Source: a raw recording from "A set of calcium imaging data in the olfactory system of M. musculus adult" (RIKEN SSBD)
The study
In vivo two-photon GCaMP imaging at several stages of the adult mouse olfactory system, comparing activity during nasal airflow and during odors at several dilutions.

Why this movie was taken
It is one trial of a concentration series with valeraldehyde, benzaldehyde and blank trials; nobody chose it for what it shows, and it may be uneventful. A living, tracheotomized mouse receives artificial sniffing, one cycle per 0.6 s (inferred). GCaMP3 reports calcium in mitral/tufted cells, probably their dendrites in glomeruli (inferred). Odor: benzaldehyde 1:900 (inferred from the file label). Stimulus times are not recorded; onset at about 55 s is inferred from other sampled trials, and the offset is unknown. Both panels show the same 509 x 24 µm strip, about 0.66 µm per displayed pixel. Top: fluorescence in gray, fixed contrast, lightly smoothed. Bottom: dF/F against the mean of 48-53 s, 4 µm blur: black no change, red +30%, yellow +80%, white +150% or more, blue -25%, cyan -50%. 207 frames, 0.106 s apart, each the mean of 3 scans, cover 48.0 to 69.8 s of a 73 s recording. There is no motion or bleaching correction, so movement or focus drift can also produce colour; detector offset was not subtracted.

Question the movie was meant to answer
Does calcium signal in the strip change during the trial, and if so where, when, in which direction, and with any relation to the sniff cycle?

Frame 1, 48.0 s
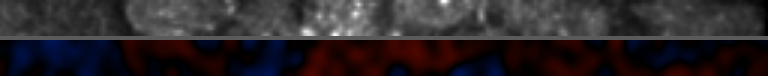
The strip most likely crosses a row of glomeruli in the olfactory bulb, where mitral and tufted cells spread their apical dendritic tufts to receive sensory axons. GCaMP3 fills these cells, and the labelled neuropil forms rounded domains about 45-80 µm across, separated by dimmer gaps that probably hold unlabelled periglomerular cells, glia or vessels. Adult mouse glomeruli have a median effective diameter near 78 µm (PMC12686850); the narrow strip may cut the smaller ones off-centre. Small bright spots within some domains may be thicker dendrites or strongly expressing processes; their brightness alone does not show that they are active.

From other work, each glomerulus pools axons from sensory neurons expressing one odorant receptor. Their glutamate depolarizes the tufts and lets calcium in, while local interneurons restrain the output. Airflow alone can drive sensory neurons, largely through mechanosensitivity (PMC8007577), so artificial sniffing may pace activity every 0.6 s before any odor. Benzaldehyde should then excite some glomeruli, and may suppress others through lateral inhibition or reduced sensory drive.

At this moment, about 7 s before the inferred odor onset, the cells appear to be at their airflow baseline. Calcium signal lies within about 5% of the reference in every domain, slightly up in the central pair and slightly down at the left end, as expected from ongoing activity, noise or slight brain movement. One frame cannot reveal sniff locking.

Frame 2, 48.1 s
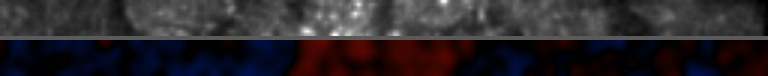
Two neighbouring domains at the centre of the strip, including the brightest at rest, carry slightly more calcium signal than their reference, on average about 6-7% and locally about 10%, while the others sit at or a little below it. The rise spans both domains, about 110 µm together, and stops close to their edges. Because a dim gap separates them, they are probably two glomeruli whose mitral and tufted dendrites are being driven at nearly the same moment. The timing, well before the inferred odor onset, would fit airflow-driven activity in a subset of glomeruli, but this is a guess until the rise falls and returns about every 0.6 s.

The domain immediately to their left stays weakly below its reference, while the larger one beyond it, second from the left, slipped from about 2% above to 3% below within 0.1 s. A change that small could be a fading transient, noise or slight brain movement. The resting structure is otherwise unchanged.

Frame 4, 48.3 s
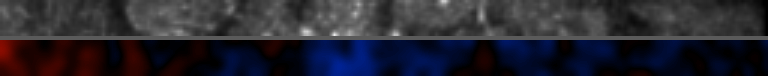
The two central domains have lost their extra calcium signal within about 0.2 s, while labelled neuropil at the left end of the strip has gained some. The brightest central domain fell first, from about 7% above its reference to 9% below. Its right-hand neighbour was still near its reference when that drop began, and is now about 5% below it. The left end rose over the same interval to about 6% above reference, reaching 10% in places.

In other work, airflow drives different glomeruli at different phases of the sniff, so these staggered, opposite changes could be mitral and tufted tufts taking turns. A fall of some 16% in 0.2 s is quick but possible for this indicator: purified GCaMP3 releases calcium with a half-time near 0.13 s at 37 °C (PMC4630588). The bright spots barely moved sideways, although a small focus or tilt change could still contribute. Only about half a sniff cycle has been seen, so a repeat near 0.6 s is needed to support pacing by airflow.

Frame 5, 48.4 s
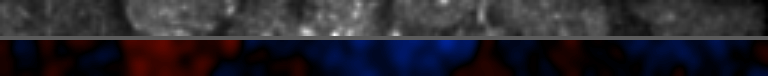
One glomerulus-sized domain, the rounded one second from the left, now carries about 6% more calcium signal than its reference, up to 10% in places, having sat close to it 0.1 s earlier. The rise begins sharply at the domain's left border and covers most of its width, so its mitral and tufted dendrites may be brightening as a unit, as common sensory input would make them do.

The left end, meanwhile, has lost most of its small rise, falling from about 6% to 1%, so it may have peaked just before its neighbour. The brightest central domain is recovering toward its reference, while its right-hand neighbour has become the lowest.

These domains are therefore fluctuating separately, which uniform bleaching would not produce, though slight tilt or focus shifts acting on uneven neuropil could. At 0.4 s, the record still covers less than one sniff cycle, so airflow pacing remains untested.

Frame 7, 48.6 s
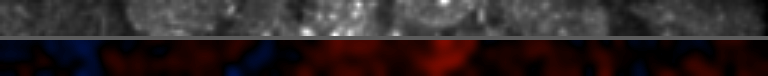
The two central domains have regained calcium signal, about half a second after they last stood above their reference. Both passed through near-baseline about 0.1 s ago. The brightest is now about 6% up and its right-hand neighbour about 8%, reaching 15% in its right half. This first return is roughly what airflow driving their mitral and tufted dendrites every 0.6 s would produce, though a single repeat cannot establish pacing.

The second domain from the left peaked earlier, at about 6% for 48.4-48.5 s, and has begun to fade. If the lag recurs, these glomeruli may be driven at different sniff phases.

Movement remains a rival, because the mouse also breathes through its trachea and brain motion may have a similar rhythm. However, the bright processes have shifted sideways by less than about 0.2 µm, so any such movement would have to be mainly in depth.

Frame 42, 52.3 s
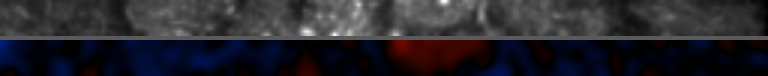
The mitral and tufted cell tufts are cycling around an unchanged airflow baseline, with different glomeruli peaking at different phases. Since 48.6 s the brightest central domain has risen six more times, on average every 0.60 s, swinging by roughly 15% of its resting signal in most cycles. Its right-hand neighbour follows it by just under 0.1 s, the left end by about 0.3 s and the second domain from the left by 0.4-0.5 s. Now only the right-hand central domain remains raised, by about 6%, while its brighter neighbour is back near reference. The smaller domain just left of the central pair shows only irregular wandering of a few percent.

Airflow-driven input arriving at different sniff phases is the likely cause, and a no-odor trial of the same series shows the same order of peaks. Because the reference averages many cycles, the lows are probably troughs rather than inhibition. Movement is a weaker explanation, since each domain brightens and dims as a whole with almost no sideways displacement, though small changes of depth cannot be excluded. Nothing sustained has emerged before the inferred odor onset.

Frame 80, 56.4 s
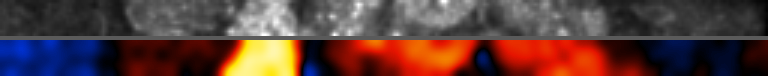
Mitral and tufted cells in several glomeruli have moved from the airflow baseline into a strong, selective response, probably to benzaldehyde since it arose at 55.0 s. The right-hand central glomerulus leads, already about 20% up while the tufts just left of the central pair are still at baseline. Those tufts, dim at rest, follow about 0.1 s later but climb higher, averaging about +130% by 55.8 s and staying above +100% throughout a cycle. The right-hand central glomerulus peaks near +100% at 55.5 s and has already eased to about +40%. Its left-hand neighbour rises only about 10%, mostly on the side facing it, so the central pair are probably separate glomeruli with different receptor input.

Sniff pacing rides on the response. The second domain from the left peaks near +30% at about 56.0 s, then falls to +7%. The large glomerulus right of centre joins only from 55.6 s and peaks about 0.3 s later in the cycle, at +30%. These staggered onsets suggest that receptors differ in how quickly the odor recruits them. Tissue shifts below about 0.5 µm cannot explain the main rises.

The left end drops to about 13% below reference by 56 s and loses most of its sniff rhythm, suggesting suppression of airflow-driven activity. Lateral inhibition could do this, but reduced sensory drive is a strong alternative: in mouse bulb, suppressed mitral/tufted calcium usually accompanies reduced glutamate input (PMC8059884). Low patches at the left margin of the central pair and in the process at its right border may reflect such suppression or a small focus change.

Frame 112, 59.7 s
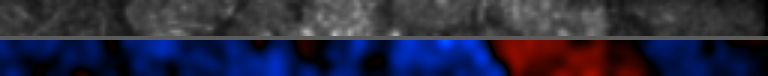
Two strongly driven glomeruli have fallen silent while a third is still being excited. The tufts just left of the central pair have gone from above +100% through baseline at about 57.8 s to roughly 11% below reference. The right-hand central glomerulus crosses baseline at about the same time and is now about 14% below, with little sniff rhythm left.

The large glomerulus right of centre peaks later, near +40% at 56.9 s, and is still cycling between about +10% and +30% around 59.3 s, so sniff-paced odor drive has probably not stopped. The left-hand central glomerulus sinks to about 14% below reference at 58.0 s with a weak rhythm, then resumes clear pulses that reach +8% at 59.5 s, about 0.2 s after the large glomerulus. The second domain from the left has also sagged to 5-11% below.

Unequal adaptation is therefore the likeliest reason for the early endings: sensory neurons that benzaldehyde drives most strongly may stop signalling while the odor continues. In anesthetized mice, weaker glomerular responses after prolonged odor come mainly from adaptation in the periphery rather than failing transmission in the bulb (PMC4585128). Local inhibition could add to the undershoots by blunting the airflow drive. The left end has eased to about 3-12% below and has regained a rhythm. Bleaching or focus drift could add to the widespread lows, but not readily to these separate time courses.

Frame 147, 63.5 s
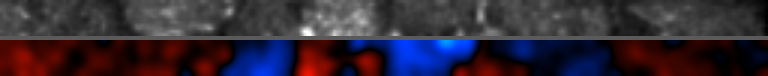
Several glomeruli switched state almost together at about 61 s, most probably because the odor stopped reaching the nose. Until 60.7 s the large glomerulus right of centre was still pulsing to about +20%. It then missed its next sniff pulse, fell below reference by 61.4 s, and settled near 10% below with almost no rhythm. Within the same few tenths of a second the left end moved from about 10% below reference to above it, the second domain from the left resumed its sniff rhythm, and the left-hand central glomerulus leapt to about +28%. The right-end domain, flat since the odor response began, also started to pulse. Other odor trials of this series show abrupt changes near 61-62 s too, which fits a stimulus of about 6 s.

For the left end, this timing fits release from odor-evoked suppression, whether that was lateral inhibition or reduced sensory drive. The left-hand central glomerulus now cycles between about +2% and +25%, including a pulse at 62.9-63.0 s.

The strongest responder and the right-hand central glomerulus do not take part. They stay about 13% and 20% below, with almost no sniff rhythm, although their responses ended some 3 s before the switch. Because undershoot follows prior excitation, adapted sensory neurons or depressed release from their axons seem likelier than lingering inhibition alone. Border processes brighten only gradually after 62 s, so some focus drift may affect the steady offsets but not the abrupt switch.

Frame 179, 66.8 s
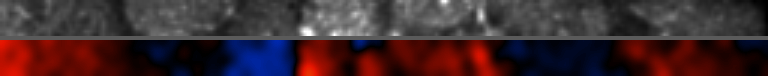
The glomeruli are recovering their airflow rhythm in an order that roughly follows how strongly they were driven. The large glomerulus right of centre has come back to within about 6% of reference, with a weak cycle. The right-hand central glomerulus, nearly flat and about 18% below reference at 63.5 s, begins to pulse near 65 s and now swings between about -12% and +11%, with rises at 66.3 and 66.8 s, close to one sniff apart. Only the strongest responder stays about 14% below and unmodulated.

This graded recovery fits fading adaptation in sensory neurons or depression at their terminals, though steady focus drift could also hold the strongest responder low.

The left-hand central glomerulus swings most, from near 0 to about +27%, peaking near 66.6 s, about 0.3 s after its right neighbour. Before odor they rose within 0.1 s of each other. The left-hand one has kept almost the same phase since then, so it is the recovering right-hand glomerulus that now fires at a different time, perhaps because an early part of its input is still depressed or because local inhibition delays it. The right-end domain, nearly rhythmless during the odor, now pulses to about +20%. Tissue moving as one block would not readily produce these opposite swings, but the persistently raised border processes suggest that some focus offset remains.

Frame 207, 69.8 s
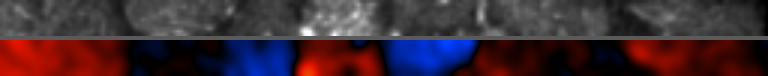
The right-hand central glomerulus first strengthens its recovering rhythm and then loses it. Its mitral and tufted tufts pulse to about +23% at 67.5 s, +19% at 68.1 s and +16% at 68.7 s, but from 69.0 s they stay below reference for a whole cycle, easing only to about -2% at 69.3 s before sinking to about -16%. Fading adaptation alone should not reverse, so the airflow drive to this glomerulus may be intermittent, or local inhibition may have returned. The bright process at its border remains raised, so a gross focus change is unlikely, though a small one remains possible.

Elsewhere sniff pacing persists in sequence. The left end is high near 69.2-69.3 s, the second domain from the left at 69.4-69.5 s, the left-hand central glomerulus near +30% at 69.6 s, and the left end again, about +20%, at 69.8 s. The right-end domain still pulses to about +20%. The large glomerulus right of centre now reaches about +10-15%, having recovered from its undershoot. The strongest odor responder remains about 13% down and nearly unmodulated. Its depression has outlasted its own response by about 12 s and the probable end of the odor by about 9 s, unless focus drift sustains it.

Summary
Each glomerulus probably pools axons from sensory neurons sharing one odorant receptor onto mitral and tufted dendrites, whose calcium GCaMP3 reports. From 48 to 55 s, airflow probably paced weak, staggered cycles of 0.60 s and roughly 5-15% from trough to peak, in nearly every glomerulus except the dim one left of the central pair. At 55.0 s the right-hand central glomerulus responded first. About 0.1 s later the dim tufts left of the central pair jumped, averaging about +90% within 0.2 s and +130% by 55.8 s, with parts above +150%. They returned to reference by about 58 s. The large glomerulus right of centre joined at 55.6 s, peaked near +40% at 56.9 s and was still driven at 60.7 s. At about 61 s several glomeruli switched together: the large one fell below reference, while the left end, the second domain, the left-hand central glomerulus and the right-end domain gained signal or rhythm. This is probably the end of a stimulus of about 6 s, so the strongest responder fell silent while odor was still present, as peripheral adaptation would predict. It then stayed about 10-15% below reference to 69.8 s. The left end, about 13% down early in the odor, rose to about +20%.

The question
Yes, calcium signal changes, and the movie answers most of it. The clearest increases are in the strongest responder (55.1-57.9 s, about +130%) and the right-hand central glomerulus (55.0-57.6 s, about +100%), with smaller ones second from the left (+30% at 56.0 s) and right of centre (+40%, lasting to 61 s). Decreases follow in the strongest responder and the right-hand central glomerulus, which recovered pulses from about 65 s to 68.8 s before sinking again. The left end fell during odor and rose after it. Cycling at the 0.6 s sniff period precedes odor and persists with a repeatable order of phases, also seen in a no-odor trial. The strongest responder shows little clear pacing. Without a sniff record, locking is unproven, but movement is an unlikely source: sideways shifts stay below about 1 µm, and the depressed glomeruli lose the rhythm while their neighbours keep it. Benzaldehyde as the cause of the large responses is supported by their absence in the no-odor trial. That blank does show modest increases, up to about +27%, in the left-hand central, large right-hand and right-end glomeruli between about 55 and 62 s, so small changes there need not be due to odor.

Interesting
First, the strongest responder's undershoot lasts about 12 s with little recovery. The no-odor trial shows no such lasting drop, the 1:100 trial repeats it, and after a strong valeraldehyde response the same glomerulus dips and then recovers, so it probably follows excitation rather than focus drift or bleaching. It could reflect lasting loss of airflow-driven input. Confidence that it is real is fairly high, but its cause is unknown; presynaptic calcium or glutamate imaging with a focus-stable second fluorophore would separate adaptation from inhibition.

Second, the central pair peaked within 0.1 s of each other before odor, but about 0.3 s apart after 66 s. The left-hand glomerulus barely changed phase, so the right-hand one moved within the sniff as it recovered; in the no-odor trial the pair stays together. Confidence is moderate, from about seven cycles in one trial; averaging aligned to recorded airflow over many trials would test it.

Third, the strongest responder's signal fell to half its peak 0.2-0.3 s sooner along one edge of the strip, where the late sniff pulse near 56.8 s was weaker. Different dendrites, perhaps mitral versus tufted, may decay at different rates within one glomerulus, or the edge may include neighbouring neuropil. Confidence is low; sparse labelling or cell-type-specific GCaMP with full-frame imaging could tell.

